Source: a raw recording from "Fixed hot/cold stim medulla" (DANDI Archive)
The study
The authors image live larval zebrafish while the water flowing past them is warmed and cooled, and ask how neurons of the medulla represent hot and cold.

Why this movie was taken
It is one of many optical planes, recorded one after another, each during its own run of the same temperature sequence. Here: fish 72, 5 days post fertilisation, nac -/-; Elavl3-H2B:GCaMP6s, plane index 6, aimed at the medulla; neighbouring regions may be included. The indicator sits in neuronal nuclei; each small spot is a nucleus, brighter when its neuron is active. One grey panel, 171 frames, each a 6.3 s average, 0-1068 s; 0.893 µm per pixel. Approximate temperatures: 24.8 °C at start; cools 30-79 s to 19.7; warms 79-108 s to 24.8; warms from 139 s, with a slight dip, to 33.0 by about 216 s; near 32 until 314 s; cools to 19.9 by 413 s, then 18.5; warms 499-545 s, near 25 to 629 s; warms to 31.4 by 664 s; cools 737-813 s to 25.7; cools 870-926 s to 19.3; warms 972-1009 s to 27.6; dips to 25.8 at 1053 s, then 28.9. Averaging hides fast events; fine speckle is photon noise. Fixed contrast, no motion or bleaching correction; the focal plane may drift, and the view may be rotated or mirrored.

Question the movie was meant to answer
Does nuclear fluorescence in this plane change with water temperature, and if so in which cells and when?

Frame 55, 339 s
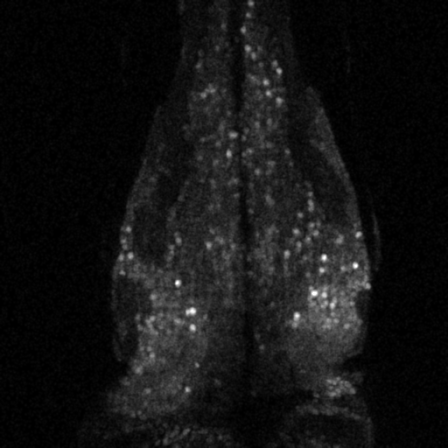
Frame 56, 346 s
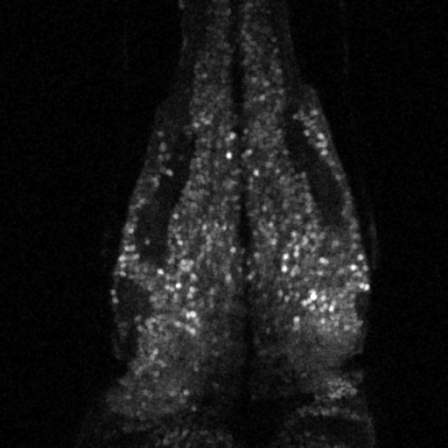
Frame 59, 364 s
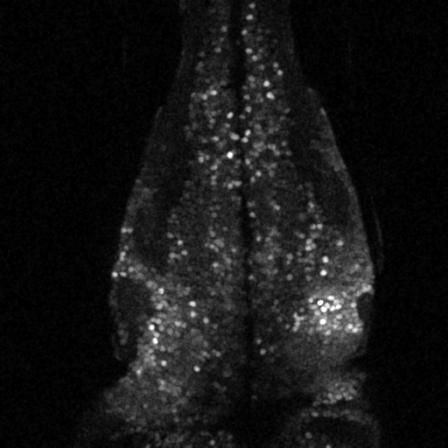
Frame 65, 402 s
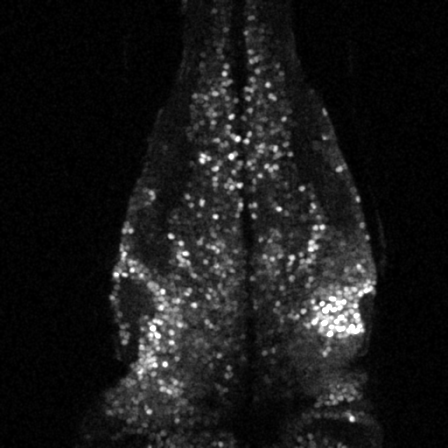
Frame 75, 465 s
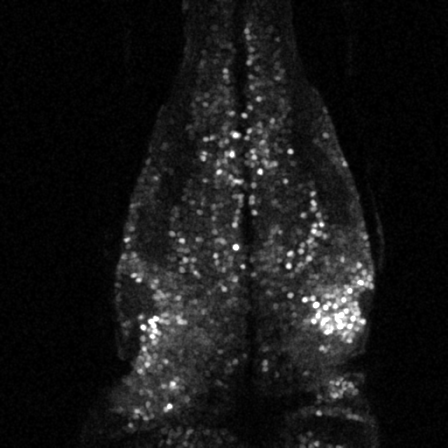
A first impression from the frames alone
A possible 'cooling-out-of-heat' cell: bright only while water falls from about 30 to 26 °C, off in deeper cold. Frames: an isolated nucleus is faint at 270-302 s, bright at 333-364 s and no longer conspicuous by 396 s. A nucleus in the same relative position is bright at 760-798 s and gone by 823 s. It does not stand out in the two coolings that start near 25 °C (57-63 s, 880-911 s), when the dense group is intense. The notes recorded its fade once but not this recurrence. Inference: it may be a warm-offset or intermediate-range cooling neuron, signalling return toward comfortable water. Both appearances follow hot plateaus, so the same thermal drift could carry one nucleus through focus twice.

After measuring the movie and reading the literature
Hindbrain cells most active while heat fades
In one larval zebrafish, at most five fully checked hindbrain nuclei lit up while hot water cooled back toward about 27 °C but not in steady heat, during warming, in cold or after a mild warm spell; a second fish has similar cells, but focus drift prevents the same check there.

Limits first. The flagged nucleus is not bright only during cooling, and the strongest version of the finding rests on five nuclei in one fish. In the second fish, focus drift leaves the key silences untested; a third fish shows none.

The nucleus is real and has a neighbour about 12 µm away that behaves alike. After drift correction it peaks at 27.3 °C in both coolings that start from heat (F 78 and 72), falls to half by 25-26 °C, and stays near 9 in both coolings that start near 25 °C. It is already partly active on the hot plateau (37 and 14). Drift does not explain its switch-off: the faint pattern of surrounding nuclei matches as well between bright and dark frames (0.83-0.85) as between the two bright epochs (0.83), against about 0.05 at unrelated positions. During warming this plane does shift, so silence there cannot be read from it. Alone, this pair could be slow heat cells that shut off near 25 °C.

The other movies take the idea further. Nuclei peaking in both hot coolings exceed chance repetition in five of six movies, for example 17 of 359 against 2.0 expected; fish 73 has 0 of 311. Of 43 distinct nuclei, 21 are quiet on the plateau, 10 keep focus through warming, cold and late cooling, and 5 satisfy everything. These five, in planes 4, 3 and 0 of fish 72, may be four neurons, since two lie at nearly the same spot in neighbouring planes. One goes from 3 and 5 on the plateaus to 41 and 39 in the coolings, and stays near zero in warming.

A useful internal control is the last cooling, 28 to 25.8 °C, at the same rate as the second hot cooling. All 10 focus-matched nuclei are silent in it. Falling temperature at that rate through 26-28 °C is therefore not enough; earlier heat, its duration, or the depth of cooling must matter. Which is untested.

Movement is a weaker rival than it first seemed: image motion was detected inside a hot cooling in only two of the five positive movies, and movements elsewhere left the class at 0.04-0.40 of peak. There is no tail record.

My reading is a sparse, history-dependent heat-offset response, about 65% likely in fish 72. 'Relief' or 'comfort' is inference. The 6.3 s averaging could not create it.

No source paper was available (ten searches). In the nearest opened work, mouse lamina I cooling responses follow end temperature regardless of starting temperature. The test needed is to vary plateau temperature and duration at fixed cooling rate, in volume, with tail tracking, in more fish.

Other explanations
1. Focus drift carrying cells in and out. For the switch-off of A and B: 5% (texture 0.83-0.85 while A falls 71 to 9). For plateau and warming silence in fish 95: cannot be excluded (0 of 16 pass). For the 5 fully checked nuclei: about 5%. Drift probably also shapes A's plateau amplitude.

2. Slow hot-active cell that builds up over minutes and shuts off below 25-26 °C: about 45% for A and B themselves, and it fits 22 of 43 nuclei. It does not fit the 5 plateau-silent, focus-matched ones.

3. Narrow-band 25-30 °C tuning: 5%. Focus-matched cells do not respond when warming through the band.

4. Plain cooling-rate cell: 5%. Cooling from 25 °C and the equal-rate 28-26 °C cooling evoke nothing.

5. Movement or arousal: about 12%. Detected whole-field motion falls in a hot cooling in the main movie (frame 56) and plane 4 (frame 124), but no event is detected there in plane 3, plane 0 or fish 95, where the responses still occur. After events outside the heat and its cooling, class activity is 0.04-0.40 of peak. There is no tail record and weak movements would be missed.

6. Temperature dependence of the indicator: under 2%; responses are cell-specific and directional.

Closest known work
Nearest opened: PMC8374708, mouse lamina I projection neurons. Same: vertebrate thermal neurons tested with ramps from different starting temperatures; cooling responses decline at stable temperature. Different: their cooling responses follow end temperature and are invariant to starting temperature, and cooling wholly above skin temperature gave none. What is left as new: cells that need a hot start and are silent in colder water, in a fish hindbrain.

PMC10624821 (opened), Drosophila: cites thermal ON and OFF responders, so offset responses as a kind are known; its own TPN-III cells respond in either direction regardless of absolute temperature.

PMC11332243 (opened), human paradoxical heat sensation: perception during cooling depends on preceding warming; no neurons.

PMC4843090 (opened), insect review: ON, OFF and ON-OFF thermal interneurons; no history gating in the passages returned.

No zebrafish heat-processing imaging paper surfaced; such work exists (memory, not tested).

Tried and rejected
- 1.5x-ratio windows with circular time shifts: 0 nuclei in the main movie, and in most movies some shifted windows found as many cells or more, since they land on other stimulus features. Not a usable null; replaced by permutation of nucleus identity between ramps.
- Finding nucleus A in planes 4, 3 or 0: best match 0.21-0.36, no better than a chance search, so A cannot be followed in depth.
- Examples dropped after a check: plane 0 (207,74), first-plateau match 0.57; fish 95 (187,200), (276,318), (259,262), plateau and warming match 0.08-0.53.
- Late rise near nucleus B at frames 77-81 is mainly an off-centre neighbour.
- Mirror test: warming-only cells also exist (12, 5, 12, 2, 11, 8 per movie), so ramp-direction selectivity is not special to cooling.
- Processing: each frame is a mean of 15 raw frames (6.3 s) with 0.8 px smoothing (1.3 px in fish 73). This cannot create a response lasting 20-100 s, two directions of response, or repeats in separate runs, but it hides fast onset and brief movements and limits peak timing to about 6 s (about 0.5-0.8 °C). No projection is involved. Display contrast is fixed per movie; bright values may clip, which affects peak size, not timing. Fish 73's extra smoothing could lower detection.

